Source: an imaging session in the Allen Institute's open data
# Running changes which motion drives inhibitory cells in a mouse's visual cortex

This mouse ran in sprints. It set off about 400 times in 69 minutes, typically ran for five seconds at around 40 cm/s, and then stopped for three or four. Its visual cortex therefore met the same stimuli again and again in two states only seconds apart.

The inhibitory cells recorded here did more than turn their responses up or down between those states. During pauses, they responded about equally, on average, to dots that all moved together and to dots mixed with noise. During runs, noisy motion drove them about 25% more strongly than coherent motion, and a few cells reversed their preference outright. Running also strengthened a second preference: in three higher visual areas, most cells favoured motion from front to back, the way the world slides past a running animal.

## The cells and the experiment

Parvalbumin (PV) interneurons are the fast-spiking inhibitory cells of cortex. They collect excitation from many nearby pyramidal cells and return inhibition close to the cell body, where it controls firing. They are known to be broadly tuned, and are often treated as a gauge of total local activity. Their wiring has structure, though: a PV cell most strongly inhibits the pyramidal cells that excite it most and share its selectivity (Znamenskiy et al., 2024). What drives a PV cell thus hints at which activity the circuit is holding in check.

In this Allen Institute OpenScope session, PV cells of an adult female mouse carried the calcium indicator GCaMP6s. They were imaged 121–258 µm deep, in layer 2/3, in primary visual cortex (V1) and in three higher areas: anteromedial (AM), anterolateral (AL) and rostrolateral (RL). Labelling was sparse, and bright cells often appeared in two imaging planes. Without those copies, fragments and faint objects, 33 distinct cells remained: 6 in V1, 6 in AM, 12 in AL and 9 in RL.

The mouse was head-fixed on a running disc, with no task or reward. It saw small grating patches that mapped receptive fields, a short series of large gratings, and two minutes each of grey and black screen. Then came 2,024 one-second presentations of bright dots moving on black, half a second apart. Dots filled a small central patch, or the whole screen ("wide-field"), most often with the patch moving in a different direction. On most trials either all dots in a region moved together ("coherent") or 60% did ("noisy"). The dots took no account of the mouse's own movement.

Response sizes below are changes in fluorescence, as a percentage of a cell's baseline. They follow firing slowly and do not resolve single spikes. Dot responses are measured from the start of each trial, when fluorescence was still falling from the last, so they understate the full drive.

## Running tilts PV cells toward noisy motion

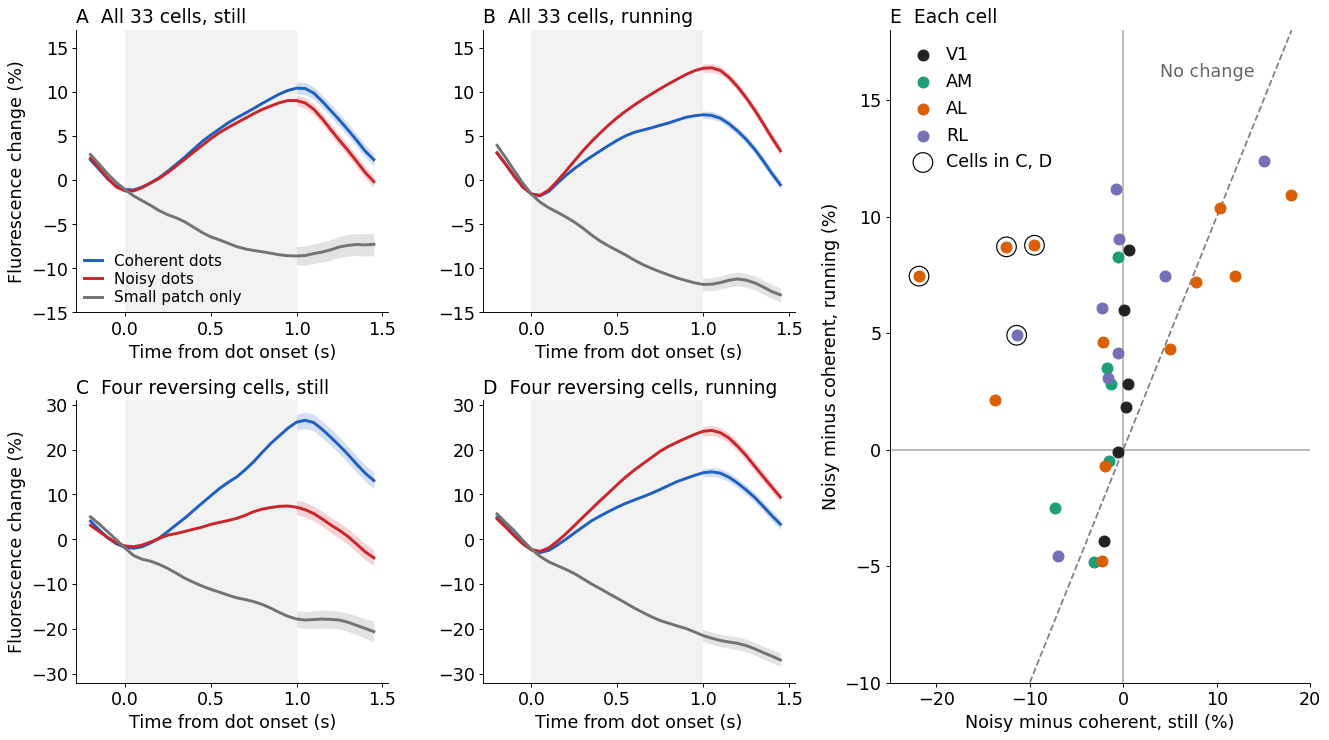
When the mouse stood still, the average cell responded to wide-field dots with 7.8% if they were coherent and 6.8% if they were noisy, a difference within chance (panel A). When it ran, the figures were 6.1% and 10.5% (panel B). With only the small patch on screen, fluorescence instead fell, by 8% at rest and 10% during running. Measured from that falling line, running left the coherent response at about 16% and lifted the noisy one to about 21%.

The indifference at rest concealed opposing preferences. Ten cells favoured coherent dots and six favoured noisy ones. During running, six favoured coherent dots and 23 favoured noisy ones, a majority that remained when trial numbers were matched. Fifteen cells shifted significantly toward noise and at most one shifted away (panel E). Eleven of the fifteen lay in AL or RL.

Four cells, three in AL and one in RL, crossed from one preference to the other. They did so in both halves of the dot trials, and panels C and D show the second half. At rest they gave 19% to coherent dots and under 6% to noisy dots. During running they gave 12% and 20%. The reversal held for horizontal and vertical directions alike, and neither a change of gain nor a saturating indicator can reverse the order of two responses.

Each cell's shift was repeatable, correlating at 0.90 between the two halves. Twelve cells still showed it on trials free of rapid eye movements. Pupil size, gaze position and time in the session did not account for it, and it was about eight times larger in cell bodies than in the surrounding tissue. It was not universal: several cells preferred noise in both states, and a few always preferred coherence.

The cause is open. Locomotion is known to make V1 responses more sustained (Horrocks et al., 2024), so it can reshape the input that PV cells pool. One guess is that noisy dots recruit pyramidal cells of many direction preferences at once, and running lets more of these weakly driven cells fire. A PV cell summing them all would then gain most from a mixture. A plainer possibility is that noisy dots contain more flicker, and running favours rapidly changing input. This session cannot separate the two.

## Three higher areas share a preferred direction

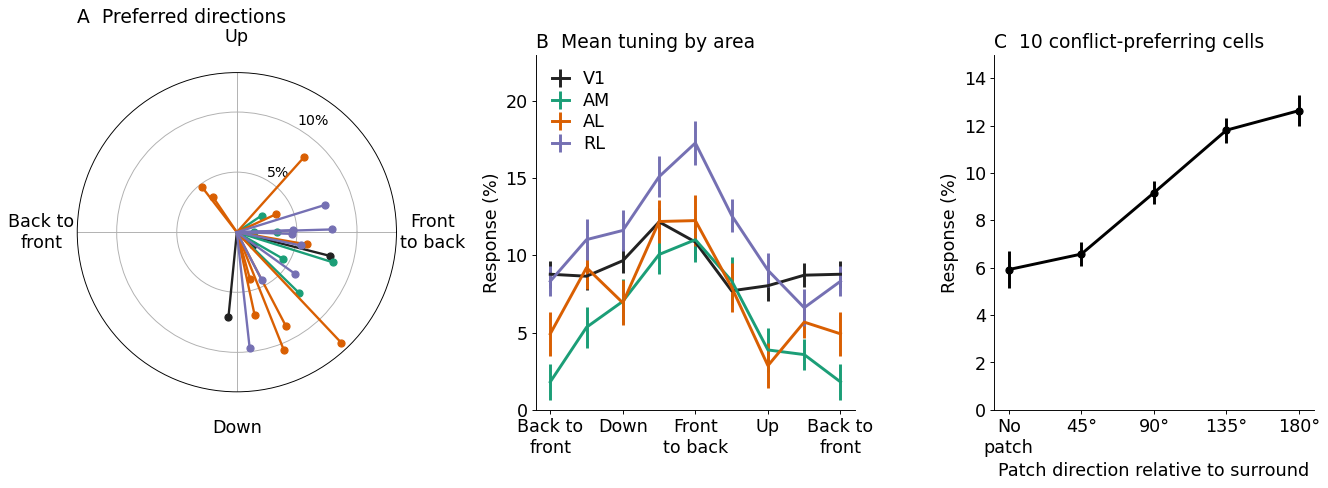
If a PV cell averaged neighbours with evenly scattered preferences, it would have almost no preferred direction. Yet 27 of the 33 cells had a reliable one, and 24 of those pointed into the front-to-back half of the circle (panel A, where line length shows the depth of tuning). Their mean direction lay 23° below horizontal. AM, AL and RL all leaned the same way (panel B). V1 had no such bias as a group, and only one of its six cells clearly preferred front-to-back motion.

The average cell gave 13% to front-to-back dots and 6% to back-to-front dots. This is a tilt on a broad response: allowing for the fall from the previous trial, the ratio is about 1.5. The mouse itself reacted to direction, slowing by about 2 cm/s for front-to-back dots, but the bias was also present when it stood still (11% against 7%). Gratings gave only weak support, with a similar population bias but hardly any individually significant tuning in 80 trials.

Preferences were stable over time, moving by a median of 15° between the first and second halves of the dot trials. They were less stable across states. Running about doubled the front-to-back advantage (15% against 4%), and swung the population's preferred direction from about 50° below horizontal to about 20°. Individual preferences differed by a median of 41° between rest and running, where chance would give about 12°.

A front-to-back bias is known in V1 at low contrast, both in layer 2/3 pyramidal cells and in another interneuron class, the VIP cells (Millman et al., 2020). PV cells in the higher areas may inherit a similar one, although the pyramidal bias in V1 vanishes at high contrast. Pooling cancels the private preferences of many inputs and keeps whatever bias they share.

It is tempting to see inhibition matched to the visual flow of running, which goes backward and downward over the ground. One observation argues against an exact match. Above the horizon that flow goes backward and upward, but the four cells with the highest receptive fields all preferred directions below horizontal.

## Some cells respond to disagreement between centre and surround

Ten cells grew more active as the direction in the central patch turned away from the direction around it (panel C above). They gave 5.9% to a uniform field, 6.6% when the patch differed by 45°, and 12.6% when it moved the opposite way. The patch had a border at every angle, so a border alone does not explain the rise. The effect was similar at rest and during running, but more than twice as large with coherent dots as with noisy ones. Five cells identified in the first half of the trials rose from 6% to 16% over the same angles in the second half.

One possible mechanism is surround suppression that is strongest between matching directions. An opposing patch would release pyramidal cells from it, and PV cells would report the extra activity. Alternatively, these cells' wide receptive fields may simply take in both motions and sum two pools of input. Either may be related to the preference for noise, since both stimuli contain several directions. Across cells, however, the two preferences were only loosely linked (rank correlation 0.37).

One V1 cell did the reverse. It was strongly directional, giving 30% to the patch alone in its best directions and 4% in the opposite ones. Filling the screen with its preferred motion left most of the response intact, at 23%. Surrounding the patch with a different direction cut it to 5%. This cell needed no surround but was suppressed by a conflicting one, and may belong to a selective subnetwork.

## Running raises some PV cells and lowers others

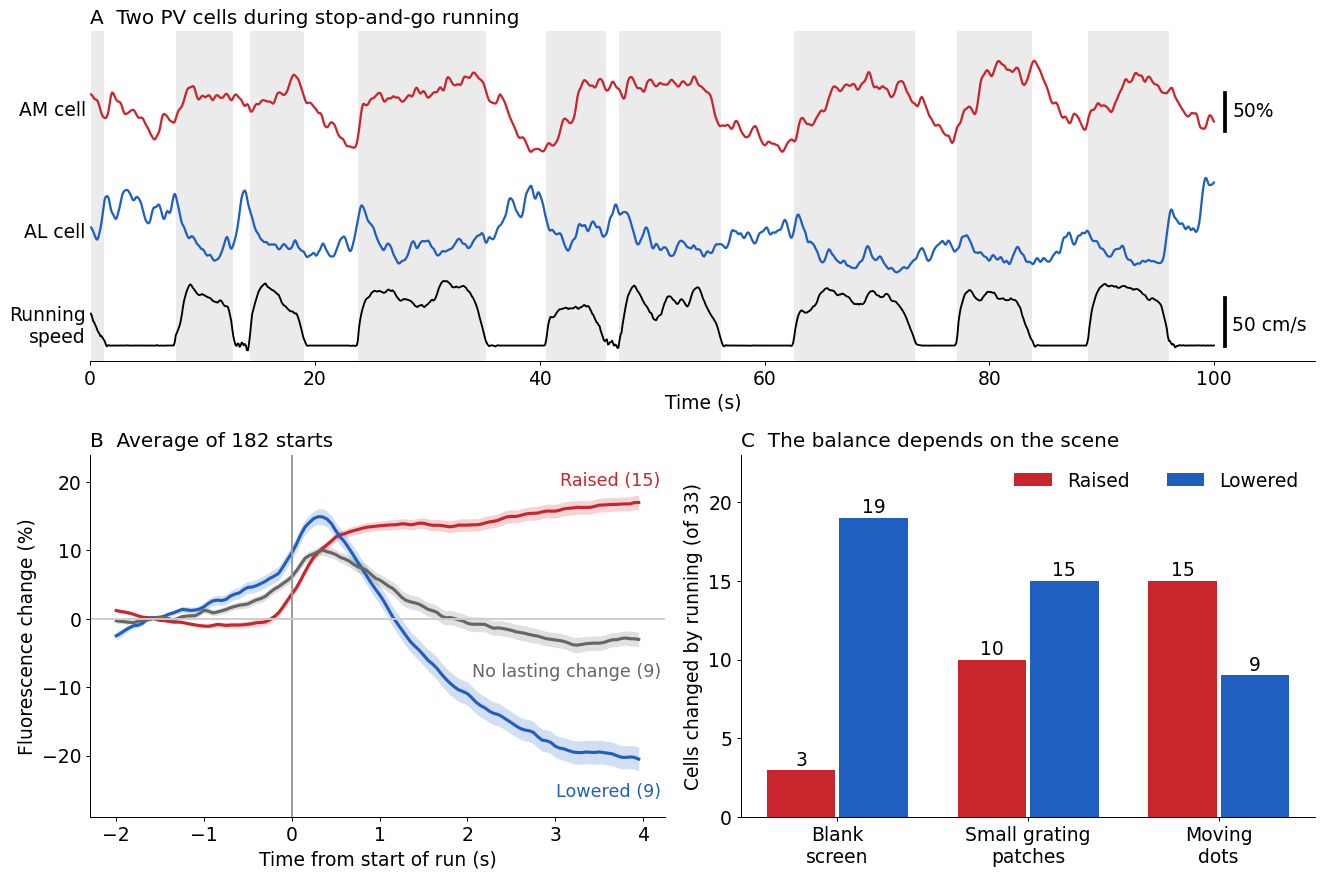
During the dots, sustained running raised 15 cells, by a median of 18%, and lowered nine, by a median of 13%. Panel A shows one of each, with runs shaded. The effect on each cell was very stable, correlating at 0.95 between halves. All six V1 cells were raised, whereas every higher area held both kinds. Two cells of opposite sign sat only 29 µm apart, and depth did not predict the sign.

The balance depended on the scene (panel C). On a blank screen, running lowered 19 cells and raised three. With small grating patches it lowered 15 and raised ten. Seven cells that running lowered on a blank screen were raised by it during the dots, and none changed the other way. The blank-screen figures are the least secure, because the mouse stood still for only about half a minute there, and each scene came at a different time in the session.

Movement of the brain is an unlikely cause, since small bright specks with little activity of their own changed by about 4% at most. Arousal is harder to exclude. Allowing for pupil size and gaze left the raised cells largely intact but shrank the median suppression from 13% to 4%.

Earlier work in V1 found that running increases PV activity during visual stimulation, and in most cells in darkness too (Pakan et al., 2016). On a grey screen, however, superficial PV cells tend to be slightly suppressed (Dipoppa et al., 2018). The blank-screen result here is closer to the second report. A plausible account is that running both inhibits PV cells and amplifies their visual excitation, so that the net effect turns positive once there is enough to see.

## Half the cells burst as a run begins

Whatever happened later in a run, all three groups of cells rose on average as it began (panel B above). In 16 cells this took the form of a distinct burst, with a median size of 15%. It reached half height about 0.1 s before the disc gathered speed, peaked 0.35 s after, and had fallen back to half by one second. Most AL cells showed it, and few in V1. About half of the nine cells suppressed by sustained running burst first. The most extreme cell, in AL, rose on 93% of starts, by 55% on average, and then sank below its resting level.

The eye also jumped forward at over 90% of well-tracked starts, about 0.1 s before the disc gathered speed. Such saccades sweep the image across the retina, and they also send a non-visual signal to V1 through the pulvinar nucleus of the thalamus (Miura and Scanziani, 2022). The sweep is unlikely to explain the burst, which was at least as large on the seven starts made in front of a blank screen. Saccades during rest produced a smaller rise, of 6%, and saccades in mid-run almost none. A saccade may still contribute: only four starts lacked one altogether, and they showed no clear burst.

These cells therefore seem to receive a signal tied to the onset of movement, of the legs, the eyes or both. It could come from motor or thalamic pathways, or from face and body movements that were not measured. Its likely effect is a brief pulse of inhibition just as the cortex changes state.

## Receptive fields move forward during sprints

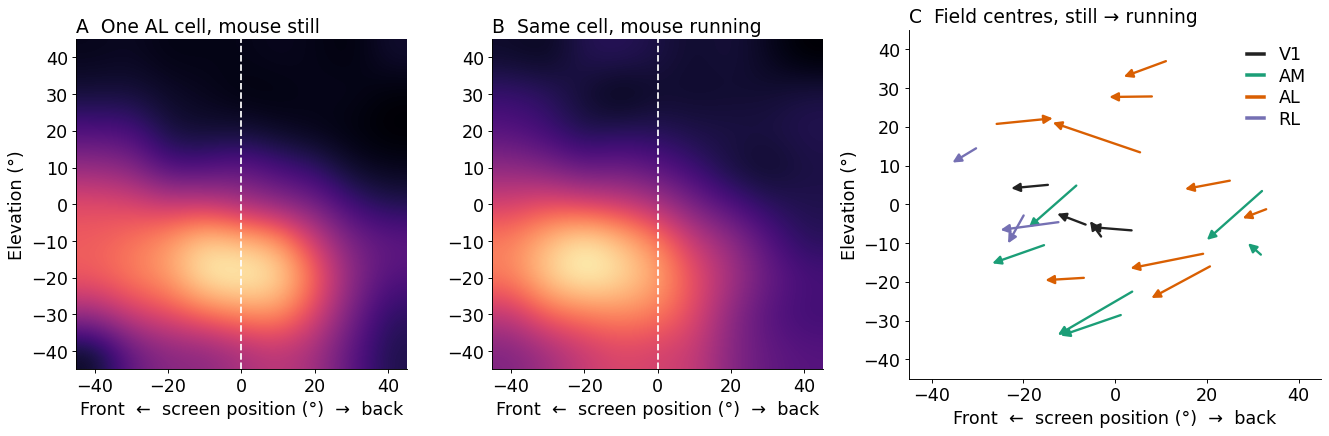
Thirty cells had repeatable receptive fields, and 22 of these were centred well enough inside the mapped region to be measured. Fields were about 24° wide at half height in V1 (four cells) and 37° in the higher areas (18 cells). Their centres differed by only about 4° between the two halves of mapping.

Running moved them further than that. In 21 of the 22 cells the field shifted toward the nose, by a median of 9°, and the typical peak response grew 1.6-fold. The explanation lies mostly in the eye, which swung forward at the start of a run and came back at the stop. Eye position accounted for all but about 2.5° of the shift, so there is little need to invoke remapping within cortex.

For a V1 cell, 9° is more than a third of its field. A small stimulus fixed on the screen is thus a different retinal stimulus in the two states. This matters for the central patch, and much less for dots that fill the screen.

## Activity is dense, with a few striking exceptions

These cells did not take turns. On a typical wide-field trial, 70% of them rose together. On a sparseness scale where 0 means equal responses to all 74 wide-field conditions and 1 means a response to only one, the median cell scored 0.32, or 0.10 allowing for the fall between trials. It produced about 11 distinct calcium swells a minute, each about 34% high and 1.3 s wide. Its largest swells, the top one in a hundred, were about three times that height. Such events probably reflect changes in the rate of continuous firing.

Movement mattered about as much as vision. In the median cell, the wide-field stimulus predicted 12% of moment-to-moment variation and running predicted 10%. In 13 cells running was the better predictor.

The largest event of the session came when dots first appeared after two minutes of black screen. The population reached 131% within two seconds, against peaks of about 75% at other times. The surge decayed with a time constant of about 21 s and outlasted the constriction of the pupil. It happened once, together with a sprint, so dark adaptation, novelty and arousal may all have contributed.

Two AM cells stood apart. One was 74% brighter on the black screen than on grey. It need not be reporting darkness, since it began rising before the screen dimmed and peaked when the dots came on. The other, the upper trace in the running figure, was the only cell whose average response to wide-field dots was negative. It had a receptive field, yet running predicted 31% of its variation and the dots predicted none.

## What this suggests

In this mouse, running changed the PV cells' activity level, their place on the screen, the strength of their directional bias and their weighting of coherent against noisy motion. If their calcium reflects their output, a running animal's cortex receives somewhat more PV inhibition when motion is mixed than when it is uniform. That could steady the circuit against a busy scene, or help coherent motion stand out from clutter. Both ideas are guesses. Pyramidal cells were not recorded, and 33 cells in one animal cannot establish differences between areas. The direct test would be to ask whether the pyramidal neighbours of these cells make the same switch when the mouse sets off.

